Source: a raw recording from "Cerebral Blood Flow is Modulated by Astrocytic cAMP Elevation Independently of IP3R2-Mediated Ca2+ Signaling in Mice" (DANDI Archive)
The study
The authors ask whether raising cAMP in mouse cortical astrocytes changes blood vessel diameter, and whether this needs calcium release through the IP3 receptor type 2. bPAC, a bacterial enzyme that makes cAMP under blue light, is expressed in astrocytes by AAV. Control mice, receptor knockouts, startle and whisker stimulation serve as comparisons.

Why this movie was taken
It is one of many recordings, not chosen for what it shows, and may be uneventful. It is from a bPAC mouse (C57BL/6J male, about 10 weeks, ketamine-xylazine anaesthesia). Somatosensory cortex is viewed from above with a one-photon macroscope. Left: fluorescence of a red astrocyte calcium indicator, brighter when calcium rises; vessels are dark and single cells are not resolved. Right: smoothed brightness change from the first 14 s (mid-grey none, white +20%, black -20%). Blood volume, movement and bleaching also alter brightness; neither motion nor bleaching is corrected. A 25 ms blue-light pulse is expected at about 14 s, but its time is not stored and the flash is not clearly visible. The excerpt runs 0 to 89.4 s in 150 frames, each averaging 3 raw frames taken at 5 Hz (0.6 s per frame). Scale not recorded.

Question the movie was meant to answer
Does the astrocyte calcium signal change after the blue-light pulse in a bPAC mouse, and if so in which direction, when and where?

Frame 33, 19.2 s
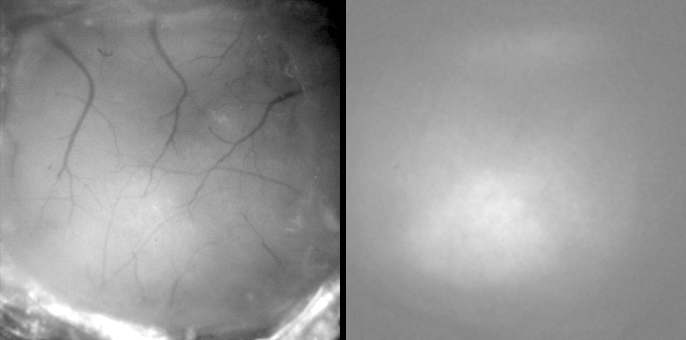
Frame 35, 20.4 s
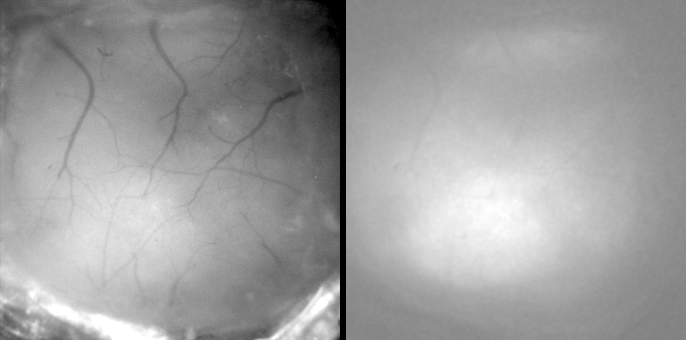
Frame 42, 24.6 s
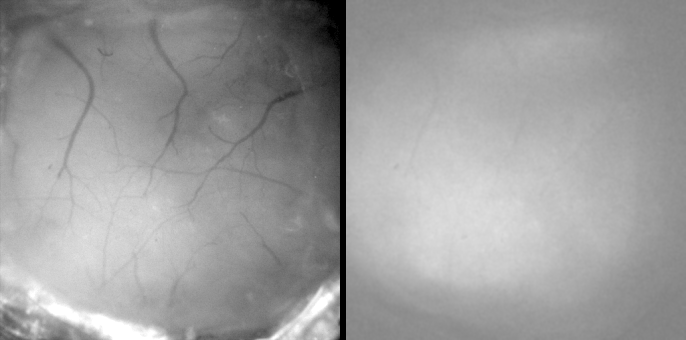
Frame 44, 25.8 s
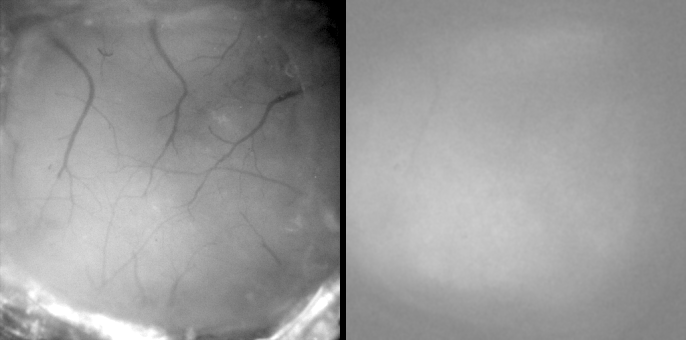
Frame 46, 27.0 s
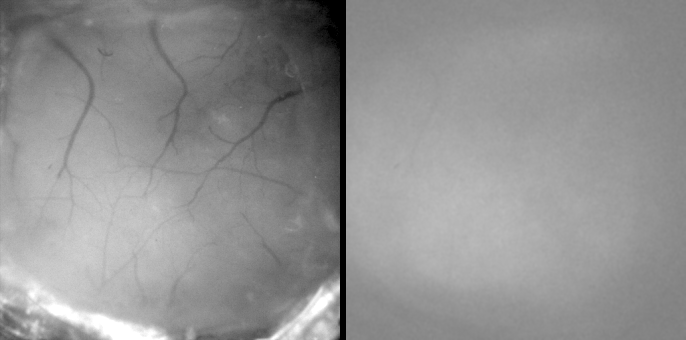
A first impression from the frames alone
The dark vessel traces look clearest after the calcium peak, a possible small delayed dilation. Seen: thin dark lines over the left and middle trunks are faint at 19-20 s, clearest at about 22.8-25.2 s when the patch signal is already falling, and fading by 27-28 s. The notes attribute them to a smaller signal rise over indicator-free vessels, which should follow the local signal. The local flanks do peak late, at about 21.6-22.8 s, so this may suffice. Inference: if the line deepens relative to its immediate surroundings beyond that, a small arteriolar dilation a few seconds after astrocyte calcium is possible. This bears directly on the study's vascular question. The contrast judgement is visual, not measured.

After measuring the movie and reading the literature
Vessel traces follow tissue calcium; no dilation needed
Dark vessel lines in the brightness-change map after the blue flash are real, but on the trunks named they rise and fall with the calcium signal of the tissue beside them and are explained to within about 2% by constant background light over the vessels, so a delayed dilation is not needed, although a very small one cannot be ruled out.

Limits first. Vessel calibre was not measured with a plasma label and oxygenation needs a second wavelength, so neither cause is directly tested. Each frame averages three raw frames and was shrunk from 512 to 340 px; this blurs small calibre changes but cannot create the late timing. Subtracting a baseline and dividing by it does create the lines, because vessel pixels contain light that does not change with calcium.

The dark lines are real. On the lower left trunk the line reaches 0.82% at 22.8 s against noise of 0.05%. It looks late because the first reader compared it with the patch centre: tissue beside the trunk peaks at the same 22.8 s. The brightness slope behind it then flattens, nearly doubling the line's visibility relative to it. From 19.2 to 26.4 s line and tissue keep a ratio of 0.064-0.076. It is lower before 19 s, and the fall ratio exceeds the rise ratio on this trunk (z 2.4), though in only 1 of 13 segments.

Dilation is not needed. Width changes beyond 2 se in 0 of 7 trunk segments, but simulated blur shows width is insensitive, whereas depth would rise about 10% for a 5% dilation of a 2-3 px vessel. So I tested depth. Vessel against tissue brightness implies a constant background of 2375-2687 raw units in all 7 trunk segments, 2414-2497 in 4 in the same mouse's second movie with a far larger calcium rise, and 2322-2534 in 2 in another mouse. With one background removed, the 7 trunk segments stay within -2.3 to +1.5% while calcium rises and falls.

Results against this: a single background does not fit all vessels exactly; thin B1 and B2 near the lower edge gain up to 13% and 6%, and a thin vessel in a second mouse gains up to 8%. A third bPAC mouse gives 2590-3358. Thin-vessel widths change in both directions (2 wider, 2 narrower of 6). Trunks narrow beyond 2 se in 3 of 10 segments of the other bPAC movies. A leftover lag is positive in 7 of 7 trunk segments, pooled +1.36%, within the largest null swing of the same movie (1.68), and +1.98% in the same mouse's second movie, beyond its largest null (1.15). It is not resolved in the other two bPAC mice, and a control swings -1.69%. Mixed light, slow fluctuation or oxygenation are as good explanations as dilation.

All 3 other bPAC movies show the same coupled deepening; 2 of 2 controls show no sustained one, though one has brief changes of up to 0.0023 at 18-22 s. Blood masking of fluorescence is known (PMC12119086). The source paper could not be read.

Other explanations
1) Delayed dilation of the named trunks, about 5%. For: pooled trunk leftover in main +1.36% of depth (null sd 0.65; largest null 1.68), positive in 7 of 7 segments but above 2 null sd in 1 of 7; in the same mouse's second movie +1.98% (null sd 0.55; largest null 1.15), 3 of 4 above. Against: no widening in 0 of 7; corrected depth is not raised, mostly slightly below baseline, during the response; not seen in the other two bPAC mice; a control swings by -1.69%; trunks look like veins (tapering, branching), an inference.
2) Earlier-timed light from the wider field mixed into vessel pixels, for the leftover, about 40%. For: a whole-field term removes it on the lower left trunk (0.0017 to -0.0002). Against: it removes little on the middle trunk (0.0011 to 0.0009) or in the second movie (0.0025 to 0.0016), and local lag predicts the leftover weakly (r 0.37 main, 0.24 all).
3) Ordinary slow fluctuation, for the leftover in main, about 35%: within the largest null value of the same movie.
4) Blood oxygenation or fill change without calibre change, about 15%; untestable with one wavelength.
5) Thin-vessel dilation (B1, B2; A_r in another mouse): corrected depth +5 to +13%. Not the vessels named; local background near the bright window edge could do it. B1 and B2 are clipped in the repeat movie, so untestable there.
6) Motion: too small. Clipping: none on main segments.

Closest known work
PMC12119086 (opened), nearest: blood volume and oxygenation occlude fluorescence in widefield and two-photon imaging, and vessel regions carry signals similar to neighbouring tissue. Same: vessels seen as dimmed tissue signal. Differs: GFP and GRAB sensors, neurons; it attributes changes to real vessel changes, whereas here calcium plus constant background suffices. Nothing new is left beyond a caution for this dataset.
PMC10487464 (opened): similar macroscope and thinned skull, Gq-driven astrocyte calcium, plasma-labelled arterioles did not change diameter. Differs: Gq receptor, plasma label.
PMC5290324 (opened): blue light alone dilates arterioles, not veins, in naive mice. Differs: longer or repeated light, two-photon.
PMC4468581 (not opened, abstract opening only): ChR2 astrocytes, fast blood-flow increase by laser speckle.

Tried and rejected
Registration script failed on a library option, rerun. Model with 10 px blurred light gives negative tissue coefficients because the blur includes the vessel; not used. Injected 2% widening was recovered (1.92%, se 0.25), but that injection scaled the apparent width; the blur simulation in a check shows real dilation would widen the profile far less, so my first reading of width as the main test was too strong. A whole-movie claim that controls are flat was narrowed: control rec_16130012 has brief trunk changes of +0.0008 to +0.0023 log units at 18-22 s, as large as the leftover. Control rec_16130066 trunk depth falls by up to 0.003. Segments with clipped pixels were left out.

